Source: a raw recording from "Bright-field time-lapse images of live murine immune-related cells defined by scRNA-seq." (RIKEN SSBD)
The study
The depositors filmed single live mouse cells, then isolated each with an automated cell picker and profiled it by single-cell RNA sequencing, which gave its type. One set covers three cell lines (T cell, leukemia, hematopoietic progenitor), the other primary blood cells. This file is from the cell-line set, apparently imaged as a mixture (inferred from the file name).

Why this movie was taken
It is one of many recordings pairing a cell's appearance over time with its sequenced type; it was not chosen for an event and may be uneventful. This cell was assigned to the leukemia line. No treatment, stimulus or control is recorded; medium, temperature and substrate are unknown. Greyscale bright field, Nikon Ti2-E, 20x objective, one focal plane; brightness is optical contrast and depends on focus, not a reporter. 30 frames, 1 min apart, 0 to 29 min. The field is a 32 x 32 µm crop, enlarged 4x (0.08 µm per pixel as shown), with fixed contrast and no frame averaging. The crop appears to be re-centred on the cell in each frame (inferred), so travel cannot be read from its position, and neighbours or debris may shift because the crop moves. Any other cell in view is of unknown type.

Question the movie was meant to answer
What do the shape, outline and internal texture of a live leukemia-line cell look like over 29 min, and do they change?

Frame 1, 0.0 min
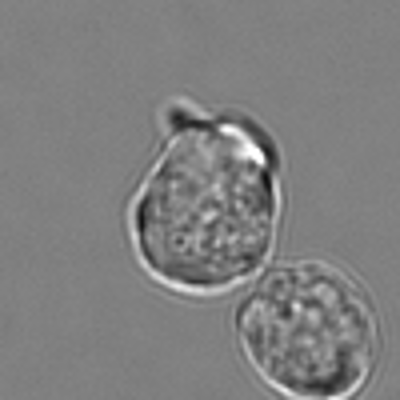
This is a mouse leukemia-line cell, a blood-lineage cell that grows without forming tissue contacts. Its outline is set by the actin cortex, a contractile, myosin-bearing mesh under the plasma membrane. Even tension rounds such a cell up, while local actin assembly pushes out ruffles and local weakening of the cortex lets pressure inflate blebs. Inside, a large nucleus normally shares the space with mitochondria, vesicles and other organelles. With no recorded stimulus, the recording asks how far the cell's own activity changes its shape and texture over 29 min, before sequencing assigns its type.

The cell is already asymmetric. Its body, roughly 11 by 14 µm, is broad and smoothly rounded at one end and tapers at the other, where a short knob projects beside a strongly refracting cap on the shoulder. These are probably membrane protrusions, partly lifted out of the focal plane: two of three other recorded cells of this line carry a similar knob at one end. One frame cannot tell a leading edge from a trailing uropod, or exclude attached material. Granules crowd the broad part while the tapered end looks smoother, so organelles may be excluded there; the nucleus cannot be outlined. The continuous, sharp margin suggests an intact membrane. A rounder neighbour of unknown type, nearly as large and with its own complete margin where it is in view, touches or nearly touches the broad end.

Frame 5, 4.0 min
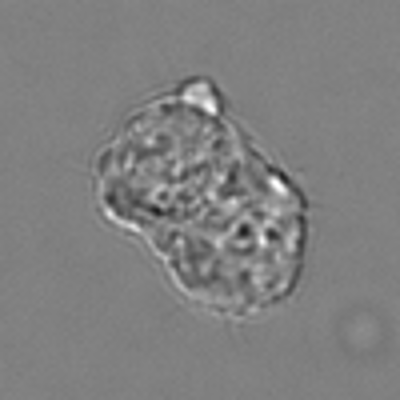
The leukemia-line cell and its neighbour go from touching to being broadly pressed together, probably through adhesion plus active crawling that pushes one over or against the other. By 1 min their facing edges have flattened, and between 2 and 3 min, the fastest step, the seam becomes hard to trace while the neighbour elongates and the first cell bulges beside the notch. By 4 min that notch has opened into a shallow waist and the neighbour is rounder again. Overlap or tilted contact could hide the membranes, so this is not evidence of fusion.

At the far end, the knob is drawn in by about 2 min and the broad cap narrows to a compact protrusion. Remodelling this quick favours actin-driven membrane over the attached debris I left open. The thick bright rims fade on both cells, which may mean flattening but could equally be a focus change. Granules rearrange within both bodies, and both margins stay continuous, as expected of intact cells.

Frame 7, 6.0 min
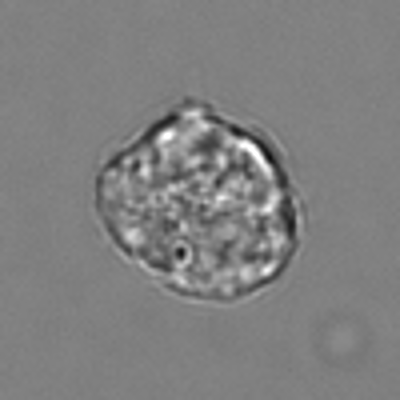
The two apposed bodies compact into one nearly round mass, probably because adhesion widens their contact while cortical tension shortens the free surface. The waist fills first on one side: by 5 min that flank is a smooth convex arc while the opposite notch persists, and by 6 min the notch is gone too. The roughly 19 µm long pair is now about 17 by 14 µm, with no traceable seam. Its projected area, about 180 µm², is much larger than either body alone (roughly 90 to 110) and close to their sum, so neither has left or slid wholly behind the other. The mass is either two cells pressed so tightly that bright field cannot resolve the contact, or one body formed by their fusion or by sisters rejoining. A single lobed cell rounding up does not fit the two closed margins seen up to 2 min.

The refracting cap broadens into a rounded blister at 5 min, then shrinks to a low nub, which fits a bleb being pulled back as its actin cortex rebuilds. A dark-centred body, probably a vacuole or lipid droplet, shifts toward the former notch, suggesting the contents flow or rotate during rounding.

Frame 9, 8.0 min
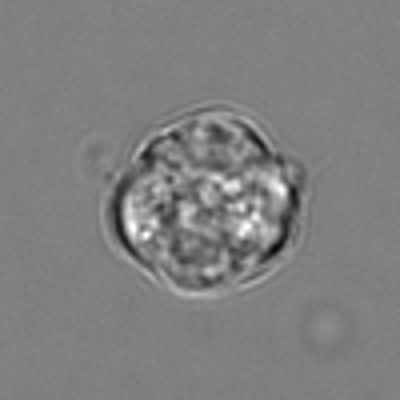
The compacted mass does not stay round: its surface keeps pushing out and pulling back lobes, as expected when a contractile actin cortex tightens in some places and yields in others. By 7 min one end has pushed out a blunt, smooth lobe about 6 µm wide with few granules, and by 8 min it has shortened and broadened. That speed suggests a large bleb or pressure-driven lobe being pulled back. Between 7 and 8 min the projected area also falls by roughly a tenth, so the mass is probably drawing up and becoming taller.

The opposite end meanwhile swells into a broad dome, set off by a shallow notch on each flank. This dome holds textured cytoplasm, so it is more than an empty bleb. It could be one of two tightly pressed cells showing its own outline again, or a region of merged cytoplasm constricted at a cortical ring; the frames do not show a continuous seam or a division. A small blister sits at one notch, perhaps the former nub carried round by rotation.

The dark-centred body is no longer recognisable, having moved or left focus, while refractile granules now concentrate below the dome.

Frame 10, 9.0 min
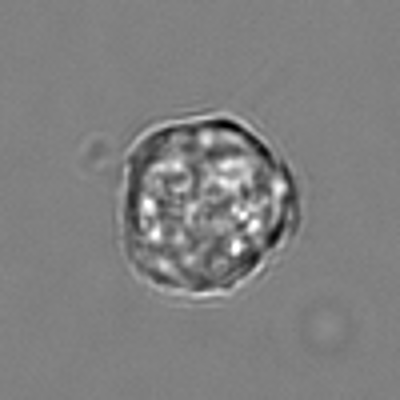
The mass (called the cell from here, whether it is one or two) draws its lobes back in and rounds up, probably as the cortex contracts more evenly and spreads the cytoplasm back through one body. Within a minute the textured dome loses its notch on one flank and merges into a broad shoulder, the blunt lobe opposite is absorbed into the outline, and the greatest length falls from about 15.5 to 14.5 µm. The outline now covers about 146 µm², the size expected of a sphere holding the volume of both original bodies. It has therefore probably grown taller rather than lost volume, and neither body can have departed.

So quick a merger suits soft lobes. The lack of a seam does not tell one cell from two, because the real boundary between the bodies had already become untraceable by 3 min.

Rounding is incomplete: one flank is straightened, and beside the remaining notch the small blister gives way to a thin crescent along the margin. This could be a bleb spreading sideways or a low membrane fold. Refractile granules now sit mainly along both flanks, so organelles are still being shuffled as the shape changes.

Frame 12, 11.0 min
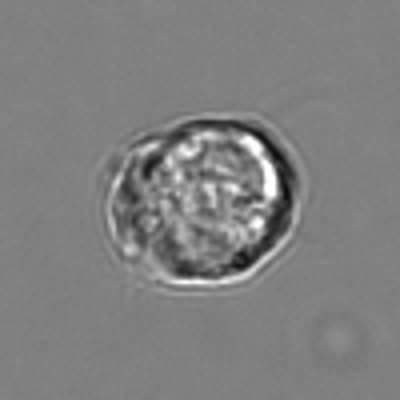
The mass resolves into a compact rounded body with a crescent of cytoplasm along one flank, either because merged cytoplasm pushes out a broad lobe behind a constricted cortex or because one cell lies against, or partly wraps, another. At 10 min a dark arc starts to set that flank off, beside a pale, granule-poor bulge that is probably a bleb. By 11 min the bulge has been reduced, the arc is clearer, and the crescent, about 3 µm wide and containing granules, meets the roughly 12 µm body at shallow notches.

This inner boundary is the clearest internal division since the two outlines were lost, but its incomplete course cannot decide the matter or show division.

On the opposite flank, the thin surface crescent persists at 10 min and is gone by 11, as expected of a retracted bleb or fold. The bright arc strengthening inside that margin may be refraction from a steeper, rounder edge. Fewer large granules stand out, through rearrangement or movement out of the focal plane.

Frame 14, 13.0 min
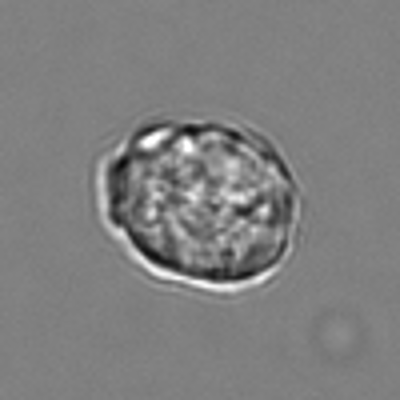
The cell takes its side lobe back into the main body, then starts protruding again at new sites, so cortical contraction and local yielding still alternate. By 12 min the granule-filled crescent and its dark inner arc are gone, leaving one smooth, nearly round outline about 14 µm across. Such a quick loss suits a transient lobe, but it does not show that the mass is one cell: its outline still encloses far more area than either original body, and a tight contact can be invisible in bright field.

Meanwhile a thin flap lifts from the opposite shoulder at 12 min and is almost flush by 13, probably a small membrane fold or ruffle being resorbed. By 13 min the cell is oval, roughly 15.5 by 13 µm, with a low, blunt lobe at one end. Beside it, a strongly refracting blister about 3 µm long has appeared at the margin. It is probably a new bleb, but a peripheral vacuole is possible. The bright arc inside the far flank fades, perhaps as that edge becomes less steep, and granules are scattered through the body.

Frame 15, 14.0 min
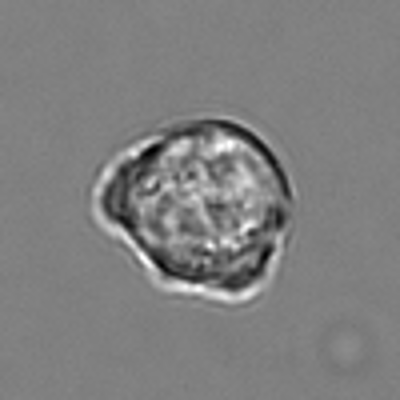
The cell pulls one protrusion in and pushes out others, so cortical yielding has shifted to new sites. The refracting blister is gone within a minute and its shoulder is now a smooth slope. That favours a retracted bleb over the peripheral vacuole I left open, although a vacuole could have moved out of focus.

The low lobe beside it sharpens into a blunt, tapered protrusion with few granules, as expected where pressure or actin assembly advances the edge faster than organelles enter. A second, broader lobe emerges at the opposite corner, set off by a notch on the far flank. The margin between the two lobes has straightened, perhaps because taut cortex spans them.

Refractile granules line the base of the new lobe, and a short dark line runs inward from the notch. This resembles the partial boundary at 11 min, so it could be a cortical fold or the edge of a stacked second cell. The remaining flank is smoothly rounded, which suggests even tension there.

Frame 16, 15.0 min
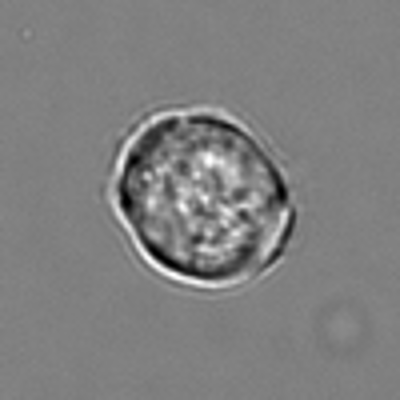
The cell pulls both lobes back and rounds up within a minute, probably because cortical contraction again becomes more even and pushes the cytoplasm back into one body. The tapered protrusion is reduced to a slight corner, the broader lobe is absorbed, and the straight margin between them now bows outward, leaving a nearly round profile about 14 µm across. Such quick reversal suits transient lobes better than steady crawling in one direction.

At the former notch, a thin, granule-free crescent about 5 µm long now caps the margin. It is probably a shallow bleb, where membrane has lifted from the cortex, although a low fold seen edge-on would look similar. The short dark line running inward from that notch is gone, as a temporary cortical fold would be. It says little about a second cell, since a tight contact need not show in bright field.

Refractile granules no longer line the lobe's base but are scattered through the body, so organelles probably moved with the returning cytoplasm or rose and sank through the focal plane.

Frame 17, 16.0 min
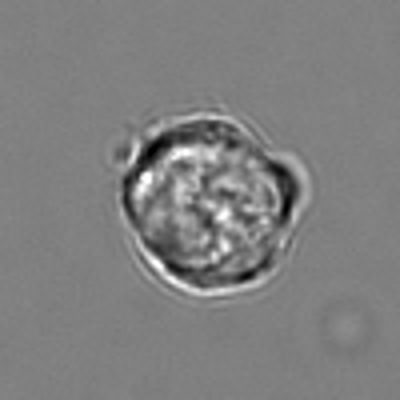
The cell keeps its rounded body, about 14 µm across, while its surface yields at new sites, so local blebbing continues without another whole-cell change of shape. The thin crescent at the former notch is largely gone, and just beside it along the margin a pale, smooth, granule-free bulge about 5 µm wide now stands out. Blebs in other cells inflate in 10 to 30 s and are retracted over 1 to 2 min (PMC4632591), so the crescent was probably a bleb that retracted as a new one inflated next to it between frames. One bleb travelling sideways, or rotation of the cell, would look similar.

The opposite shoulder has drawn back, exposing a small knob about 2 µm across. This is probably debris stuck to the dish rather than a protrusion: a spot lies at the same place, relative to the out-of-focus particle, beside the cell at 7 to 9 min, and the cell's margin covered that place at 13 to 15 min.

Granules sit in a central mass behind a darker, smoother rim, thickest near the knob, as if organelles had been drawn inward. No notch or seam marks a second body, though a tight contact would not necessarily show.

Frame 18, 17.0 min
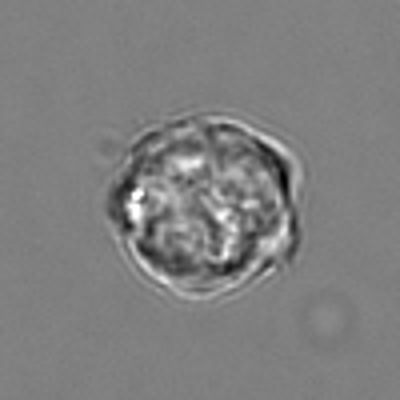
The cell remains one rounded mass, about 15 µm across, while cortical yielding keeps moving around its surface. The pale bulge flattens to a thin crescent, and a smaller bulge with a bright interior appears farther along the same flank. As between 15 and 16 min, this fits one bleb retracting as its neighbour inflates, or a bleb travelling sideways. On the opposite flank, a low, dark bulge rises outside a brighter cluster of refractile granules.

The debris at the shoulder now lies clear of the membrane, its distance to the out-of-focus particle unchanged. All margins have shifted away from it in the same direction and the outline's centre has moved by about 1.5 µm, so this is a small displacement of the whole cell as well as a reshaping, unless both reference objects drifted together.

The thick, smooth rim near the debris thins and texture reaches the margin, so cytoplasm may have spread outward. A short dark line enters from the nearby margin, probably a shallow cortical fold; it does not divide the cell.

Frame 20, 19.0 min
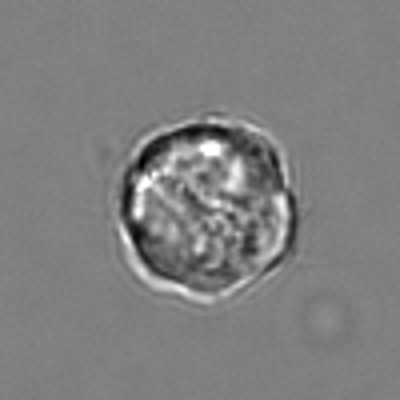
The cell pulls its surface bulges back and tightens into one compact body, probably because cortical contraction again outweighs local yielding. By 18 min the low dark bulge on one flank and the thin crescent on the other are nearly flush with the outline. The short dark line from the margin is gone too, as expected of a temporary cortical fold. By 19 min the cell has narrowed from about 15.5 to 14.5 µm across.

The smaller bulge with a bright interior flattens into a band along its flank, ending in a small step. This suggests a bleb being drawn in or spreading sideways. Elsewhere a thin, granule-free crescent thickens between 18 and 19 min, probably a new shallow bleb, so yielding has not stopped. The angular outline suggests uneven tension around the cortex.

Refractile granules now form an arc inside a thickened, smooth dark rim, through inward displacement or rotation. No seam is visible, but the outline, at nearly 150 µm², remains about half as large again as either body was at the start, so the material of both is probably still inside it.

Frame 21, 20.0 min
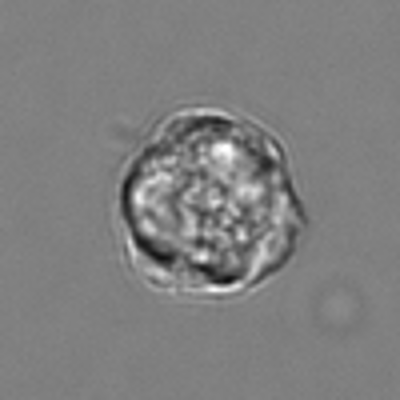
The cell's cortex yields again at several places at once, ending the brief tightening at 19 min. The thin crescent, about 1 µm deep, inflates to about 2 µm, supporting my reading of it as a new bleb. A dark arc, probably the edge of the main cell body, now lies beneath it. This arc is interrupted at one point where grey texture reaches the bulge, perhaps because cytoplasm is entering through a gap in the cortex.

On the adjacent flank, the band I thought might be a bleb being drawn in instead bulges outward around a bright inner line. Next to it, a thin flap ends in a free point, more like a membrane fold or ruffle than a rounded bleb. A low dome also rises on the far side.

The thick, smooth rim beneath that dome thins, and the arc of refractile granules breaks up as texture spreads outward. Cytoplasm probably moved back toward the margin, though focus may contribute.

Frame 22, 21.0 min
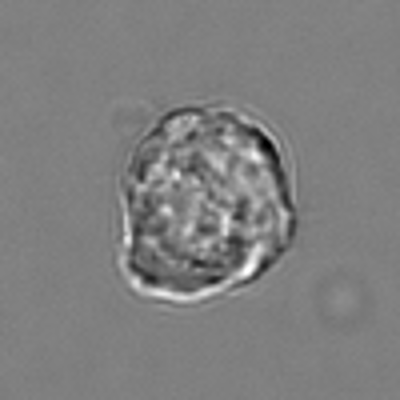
The cell fills its newest bulges with cytoplasm, which fits blebs maturing into broader lobes as the cortical barrier beneath them yields. The pale crescent that inflated at 20 min is now a smooth grey lobe about 8 µm wide and 2 to 3 µm deep. The interrupted dark arc at its base is reduced to a short remnant, supporting the idea that cytoplasm entered through a gap. Few granules have followed, so organelles probably lag behind the fluid. The low dome at the opposite end has also lost its dark underlying arc, and granular texture now reaches its margin.

The flank between them straightens, slightly concave beside the new lobe, perhaps under tension. On the far side, the pointed flap is gone, as expected of a resorbed fold, while the neighbouring bulge flattens around its persistent bright inner line.

The large refractile clusters break up and the thick dark rim shifts to another flank; redistribution or rotation is likely, though focus may contribute.

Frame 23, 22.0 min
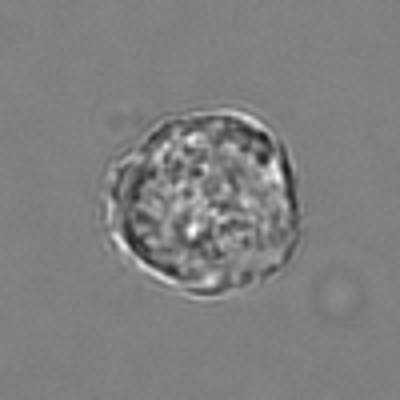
The cell absorbs its grey lobe and yields at a new site, so contraction and local blebbing still alternate within a minute. The lobe merges into a rounded body about 15 µm across, its dark basal remnant is gone, and granular texture now occupies most of that end. Organelles have probably caught up with the fluid that entered first, or the cortex has pushed both back together.

The adjacent flank, straight to slightly concave at 21 min, now carries a thin, granule-poor bulge about 6 µm long and up to 2 µm deep over a dark arc. This is probably a new bleb lifting from the cortex, although the old lobe could have shifted sideways. That flank's straightness therefore did not reflect lasting resistance to pressure.

On the far side, the bright inner line is lost and its bulge smooths into the outline, as expected of a retracted bleb or fold. Granules look finer and more evenly spread, through mixing or focus.

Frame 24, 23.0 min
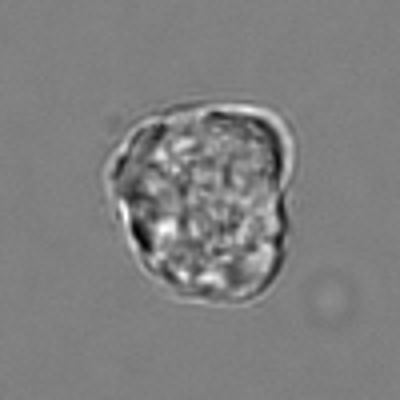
The cell loses its brief roundness as its cortex tightens unevenly, drawing in some stretches of margin while others yield. On the far flank, which had just smoothed out, a notch now separates a broad shoulder from the rest of the body. A thin, granule-free band about 1 µm deep caps that shoulder over a dark arc, probably a new shallow bleb, although refraction at a steep edge could look similar.

The bleb I described at 22 min now extends farther around the adjacent shoulder, while its other end has been drawn in to a small step. It may be spreading sideways as cortex reforms behind it, but rotation remains possible. Its dark basal arc has broken up and its interior is greyer, as expected if cytoplasm is entering, with organelles again lagging.

At the end beyond the notch, a smooth, granule-poor pocket lies inside a rounded corner, perhaps another region filled by fluid first. The notch has no continuous seam across the body, so it gives no sign of division.

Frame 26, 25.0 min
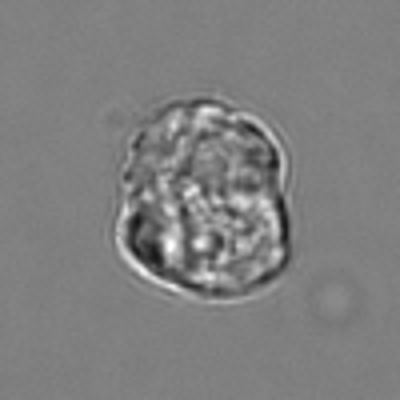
The cell keeps its uneven cortical tension and draws its left-over blebs in, narrowing from about 15 to 14 µm across. By 24 min the spreading bleb is largely retracted, but a second notch splits the end beside it into two short lobes. By 25 min these have mostly merged into a rounded dome, and the margin where the bleb had been is finely scalloped. Such crumpling would be expected where contracting cortex gathers slack membrane. The thin band on the opposite shoulder also shrinks, consistent with a shallow bleb being resorbed.

Below the scalloped stretch, a smooth corner, granule-poor by 24 min, bulges outward by 25, probably because pressure moves fluid there ahead of organelles. The earlier smooth pocket at the other corner has filled with texture, supporting that order.

The far notch persists but softens, now facing a shallow indentation, so the cell has a slight waist. No seam crosses it, so division is not shown. A bright, round body about 2 µm wide, perhaps a vacuole or lipid droplet, stands out by 25 min, through movement or focus.

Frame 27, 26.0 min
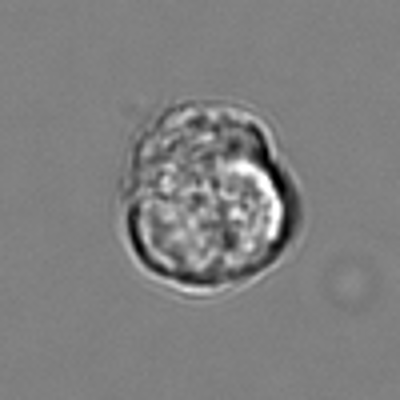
The cell tightens most of its broad end into a rounded contour while its cortex yields on one flank, so contraction and local blebbing still coexist. The granule-poor corner is absorbed and texture now fills the space inside a thick, smooth rim, again as expected if organelles follow fluid. The scalloped margin also smooths out, leaving a small step, which fits slack membrane being taken up. The projected area drops by roughly a tenth, so the cell probably becomes taller as it tightens.

The far notch deepens and sits closer to the opposite end, setting off a narrower, textured cap. It may have travelled as a cortical constriction, or rotation may have carried it. Below it, a thin grey band about 1 µm deep bulges beyond the dark rim, probably a new shallow bleb. A strong bright arc inside that rim curves inward near the notch, suggesting a steep, rounded edge. As at 11 min, this partial boundary could mark a constriction in one body or the contact between two pressed cells, but it does not cross the body and shows no division.

Measured against the particle and the debris, the cap end draws back by about 1.7 µm and the base advances by about 1.2 µm, so the cell also shifts base-first. The bright, round body is no longer recognisable, having moved or left focus.

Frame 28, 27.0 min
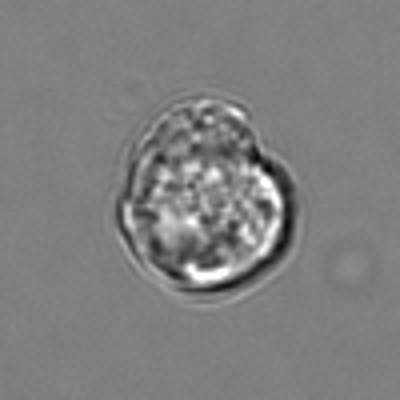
The cell squeezes its cap end narrower while the larger body stays rounded, probably because cortical tension concentrates at the constriction between them. The notch deepens, and the cap's opposite shoulder changes from broad to a smooth slope, giving a tapered, still granule-filled dome. The far-flank bleb now begins right at the notch as a rounded shoulder, so it has probably spread toward the constriction.

The bright arc no longer curves inward from the notch but follows the margin toward the base, where a separate bright segment appears. Losing that partial boundary within a minute suits a shifting constriction, but it does not exclude a contact between two cells, which bright field can fail to show.

The step on the other flank persists, and a thin, smooth band now runs from it toward the cap, probably lifted membrane or a low fold. A pale, smooth patch has appeared among the granules nearby, perhaps a vacuole or part of the nucleus.

Relative to the distant particle and faint debris, cap end and base both move about 1.2 to 1.3 µm in the same direction, so the whole cell is displaced with the cap trailing, unless both references drift together.

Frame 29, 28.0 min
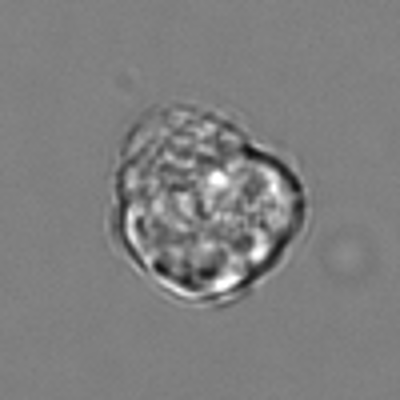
The cell lets its constriction relax while its cortex yields on the cap's other side, so tension has been redistributed again rather than pinching the cap off. The notch opens to a shallow angle and the cap broadens into the body, which widens from about 14 to 15 µm. The smooth band that I read as lifted membrane has been drawn in near the old step. Closer to the cap, a pale, granule-poor bulge about 5 µm long and 1 to 1.5 µm deep now lies over an oblique dark line, probably a bleb that spread or inflated along that band, with the line marking cortex beneath it.

The far-flank bleb no longer forms a distinct shoulder. That flank instead meets at a blunt corner with a flattened margin below, suggesting uneven tension, and its bright inner arc breaks up. A compact bright body about 1.5 µm wide and several dark ones near the base now stand out, through organelle movement, rotation or focus.

The particle and faint debris shift together again by about 1 µm, in keeping with slow displacement with the cap trailing, though drift remains possible.

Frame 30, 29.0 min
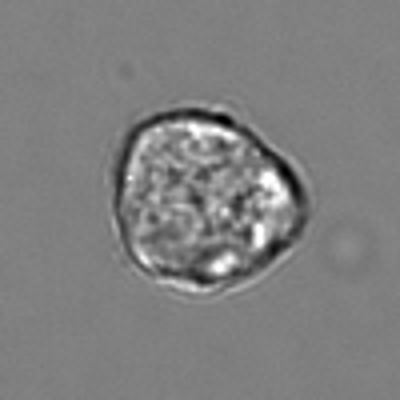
The cell absorbs its cap and rounds most of its outline, probably because cortical contraction again spreads around the margin. Within a minute the pale bulge and the oblique line beneath it disappear, as expected of a retracted bleb, and a continuous, thick, smooth rim now encloses the former cap. The shallow notch straightens into a slope, while the blunt corner beyond it sharpens into a tapered lobe, so tension remains uneven.

Granules look finer and more evenly spread, with bright clusters left near the lobe and base. The dark basal bodies are gone, through movement or rotation.

Measured against the particle and debris, the cap end and the base both hold still to within about 0.3 µm. The cap therefore disappears by broadening into the body rather than by being pulled in, and the base-first shift of the preceding minutes has paused.

The cell ends intact and still remodelling. Its outline, about 170 µm², is still much larger than either of the two bodies present at the start, so both probably remain within it; whether as one merged cell, one cell inside or around another, or a tight pair is unresolved.

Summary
This leukemia-line cell's shape probably reflects a contest between its contractile actin cortex, which rounds it, and pressure or actin assembly, which pushes membrane out where the cortex yields. At 0 min it is a smooth, tapered body with an end knob, and a second, nearly equal body with its own outline lies against it. Their boundary is lost between 2 and 3 min, and by 6 min they form one mass about 17 by 14 µm. From about 8 min its projected area, roughly 140 to 170 µm², fits a sphere-like body holding the volume of both, so neither has left. A granule-filled side crescent, partly bounded by a dark arc, appears by 11 min and is absorbed by 12.

From then on, lobes, probable blebs and folds form and disappear within one to a few minutes (13–15, 16–19, 20–22 and 23–25 min), while the body stays 13–17 µm across. The projected area rises at 22–25 min and falls at 26, suggesting slow flattening and rounding. A constriction narrows one end at 26–27 min, then relaxes. Measured against a distant particle and debris, the mass shifts by about 4 µm between 25 and 28 min, then stops. By 29 min the outline is mostly rounded, with one tapered lobe. The margin stays continuous, and neither division nor lysis is seen. Actin, myosin and pressure are inferred from other blebbing cells, not measured here.

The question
The movie answers partly. The outline clearly changes: tapered at 0 min, rounded with a side crescent at 11, nearly round with small bulges at 17, notched at 23, and rounded with a tapered lobe at 29. Most individual changes reverse, but the pair at 0 min never separates again. The interior stays granular throughout; bright clusters at 17 min give way to more even texture at 23, then gather near the lobe and base by 29. The out-of-focus particle looks the same from 4 to 29 min, so drift of the focal plane is an unlikely cause, but rotation and vertical movement of the cell still limit that reading. The nucleus is never clearly outlined. After 3 min the frames probably show the material of two cells, so they are not a portrait of one leukemia cell. Nor can one cell represent the line: of three other recordings, one cell stays round and nearly still at about 11 µm, and two keep a knob at one end while changing shape strongly.

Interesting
1. Two outlines become one without a visible seam (0–6 min), and the 11 min crescent resembles a cell partly wrapped around another. A tight doublet, engulfment, rejoining of sister cells or fusion are possible; one cell hidden wholly behind the other is not, because the mass always covers more area than either. Confidence is high that the outlines merge optically, moderate that both bodies remain, low for any mechanism. Test with two membrane dyes, a nuclear stain and z-stacks, and check the sequenced sample for doublet signatures.

2. Probable blebs seem to move around the margin (15–17, 22–23 min), perhaps as cortex detaches on one side and reforms on the other. Confidence is moderate for blebbing, low for travel, since blebs in other cells expand in 10–30 s and retract in 1–2 min (PMC4632591), so one-minute sampling can confuse replacement with movement, as can rotation. Test with labelled actin and membrane imaged every second or two, with myosin inhibition. Viability dye and dimmer light would check for stress or early death.

3. Smooth cytoplasm fills bulges before granules do (20–22, 23–26 min), perhaps because a residual cortical mesh holds organelles back. Confidence is low to moderate. Test with labelled mitochondria, a cytosolic dye and labelled actin.

